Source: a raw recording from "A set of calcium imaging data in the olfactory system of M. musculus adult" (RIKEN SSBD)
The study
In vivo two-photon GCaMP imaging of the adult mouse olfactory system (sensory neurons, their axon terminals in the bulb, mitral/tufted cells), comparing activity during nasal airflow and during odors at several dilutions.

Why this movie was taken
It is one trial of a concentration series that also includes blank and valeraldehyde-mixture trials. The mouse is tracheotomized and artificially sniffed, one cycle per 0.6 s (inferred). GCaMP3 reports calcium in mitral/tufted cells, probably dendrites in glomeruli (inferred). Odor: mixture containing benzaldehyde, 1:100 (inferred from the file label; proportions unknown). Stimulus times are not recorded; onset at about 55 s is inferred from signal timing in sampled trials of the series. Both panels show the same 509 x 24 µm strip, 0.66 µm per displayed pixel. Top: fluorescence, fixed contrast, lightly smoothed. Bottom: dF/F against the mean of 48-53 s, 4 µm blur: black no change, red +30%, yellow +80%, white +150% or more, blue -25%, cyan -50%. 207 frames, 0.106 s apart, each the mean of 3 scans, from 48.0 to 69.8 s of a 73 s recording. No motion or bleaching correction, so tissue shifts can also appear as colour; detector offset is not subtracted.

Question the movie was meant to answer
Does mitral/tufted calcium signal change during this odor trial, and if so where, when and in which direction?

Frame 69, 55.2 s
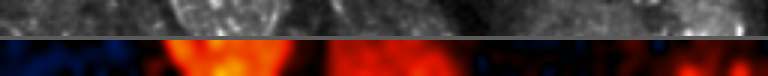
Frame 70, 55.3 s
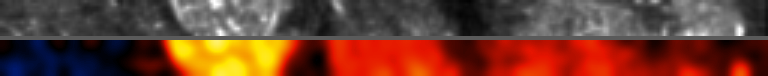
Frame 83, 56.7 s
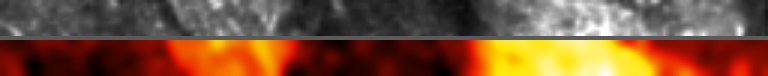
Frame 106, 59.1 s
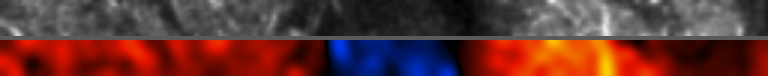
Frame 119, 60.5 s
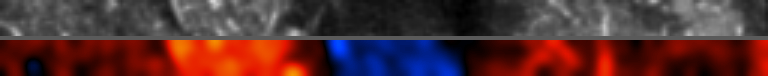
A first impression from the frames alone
Excitation turns into a lasting, rhythm-free decrease that ignores how active its neighbours are. This glomerulus rises with the first responder at 55.2 s. It is below baseline by 57.9 s and then sinks slowly to about 16-17% down with no sniff rhythm. The depth barely follows the late glomerulus, which goes from near 5% (61.4 s) to crests near 47% (63.4-64.0 s) and back to baseline (69 s). The first responder's sniff cycle does not imprint on it either. Ongoing lateral inhibition scaled to either neighbour should have modulated it. The low level is also deeper than its pre-odor sniff troughs (about 7% down), so more than the airflow crests has been lost; tonic calcium may have fallen too. Inference: receptor-level block or desensitization, lasting presynaptic inhibition, or a slow intrinsic state in the tufts. It does not recover in the roughly 8 s after delivery probably ends.

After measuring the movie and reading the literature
Strong odor nearly stops one glomerulus's sniff rhythm
In one spot of one mouse's smell center, each of two strong odor mixtures (2 of 2 trials) caused two to three seconds of activity, followed by a drop that lasted to the end of the movie and removed most or nearly all of that spot's normal sniff-by-sniff beat; the cause was not tested.

What is untested comes first. Only mitral/tufted calcium was imaged, in one mouse with one trial per condition, so receptor block, axonal inhibition and bulb inhibition cannot be told apart.

What is seen: in 2 of 2 trials at 1:100, and 0 of 3 others (two weaker doses and a blank), this glomerulus is excited, crosses below baseline within about three seconds and stays low to the end of the movie. In the main movie raw dF/F reaches -16.3%, as the first reader said. Its sniff rhythm falls from 5.66 to 0.28 dF/F points in the benzaldehyde mix and from 7.32 to 0.91 in the valeraldehyde mix. About 5% and 12% therefore remains, above noise, so 'rhythm-free' is slightly too strong. Neighbours in the main movie keep beating, so airflow continues.

The projection could not easily make this. Three scans are averaged per frame, but the 0.6 s cycle is still sampled nearly six times and shows clearly in neighbours and before odor. The display floor is not reached, the unclipped colour panel agrees, and all 12 tiles lose rhythm. No frames repeat, and dimming precedes a 1 px shift. Axial movement was not measured. The excerpt ends at 69.8 s, so recovery after that is unseen; intact rhythm before later-numbered trials suggests it.

Dose favours input overload of a sensitive channel. At 1:900 the glomerulus dips and rebounds with a large rhythm; at 1:2700 it is mostly excited. I put overload at 50%.

Several results cut against a simple story. The late glomerulus also loses rhythm in two valeraldehyde trials, once (1:2700) with a dip and no prior excitation, so inhibition or antagonism acts somewhere in this field. In Val 1:100 the residue anticorrelates with the far-left region (r=-0.77) and the late glomerulus (r=-0.59) during odor, and later follows the first responder (r=+0.59). Slopes are far below those before odor, and shared periodicity inflates significance, but 'ignores its neighbours' holds only loosely. A rise near 62 s occurs at 1:2700 without preceding block. The blank is not silent.

Tonic loss is not needed, because rough models put the sniff-driven part at 25-60% of baseline.

Nearest opened paper is PMC11908152: sensitive glomeruli weaken at high concentration. PMC7198493 shows overload silencing of mutant sensory neurons. Left as new is the lasting loss of most airflow rhythm in one glomerulus. The probable source, Iwata 2017, and Lecoq 2009 were unreadable.

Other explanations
Lasting intraglomerular or presynaptic inhibition (GABA-B/D2, periglomerular), about 27%. For: dose dependent inhibition in PMC11908152; same pixels cannot exclude it. Against: loss of about 88-95% of the rhythm for many seconds with no recovery is unusually strong.

Interglomerular inhibition, about 13%. For: G3 dips without prior excitation at Val 1:2700; negative fast correlations with L and G3 during odor; a saturated or non-linear inhibition would not scale with neighbours. Against: small slopes, inconsistent slow sign between the two 1:100 trials, and at 1:900 and 1:2700 G1 is as active early, without lasting loss in G2.

Receptor antagonism by a mixture component, about 5%. For: widespread in PMC7335155. Against: G2 is excited first; untested because components were not given alone.

Intrinsic slow state of mitral/tufted tufts, about 3%. Not excluded, no specific support.

Artefact, about 2%. Axial shift was not measured, but uniform tile loss, retained texture, dimming before the lateral shift and dose order oppose it.

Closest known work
PMC11908152 (opened, passages): nearest opened paper. Mitral/tufted glomeruli in awake mice often increase then decrease with concentration, more so if sensitive; benzaldehyde was among the odors. Same: a sensitive glomerulus whose output falls at high dose. Differs: reported as smaller responses, not rapid adaptation, and attributed to inhibition. Left as new: lasting loss of most of the airflow rhythm, seen in one glomerulus.

PMC7198493 (opened, passages): nearest mechanism. Repeated mechanical puffs at 2 Hz silence receptor neurons lacking OMP through sustained depolarization. Differs: mutant neurons, electrical recording; odor mixtures merely suppressed firing there.

PMC13116878 (opened, passages): airflow and receptor-neuron firing contribute to basal glomerular activity; no overload result in passages read.

PMC7335155 (opened, passages): mixture antagonism in receptor neurons; reduced responses, not excitation then silence.

PMC4672005 and PMC5890244 (opened, passages): concentration and adaptation change mitral/tufted output; sister cells vary.

Lecoq 2009 (peripheral adaptation at high odor concentration in glomeruli): seen only as a reference, not opened; may be nearer than all of these.

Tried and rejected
Rejected as the main cause: display clipping (no G2 pixel at the floor late; loss also in the colour panel), ROI averaging (all 12 tiles lose rhythm in both 1:100 trials), repeated frames (none), lateral shift, bleaching (neighbours do not fall alike).

Not supported as stated: 'rhythm-free' (5% and 12% remains); loss confined to G2 (G3 also loses rhythm in two Val trials); full independence of neighbours (small but clear fast correlations in Val 1:100).

Weakened: inhibition scaled linearly to a neighbour; saturated inhibition stays open. Tonic loss not required.

Not used: sniff phases of the small residue, best-lag correlations as evidence of absence, absolute brightness across trials, and the blank as a silent control, because G2 and L respond in it at 55 s.

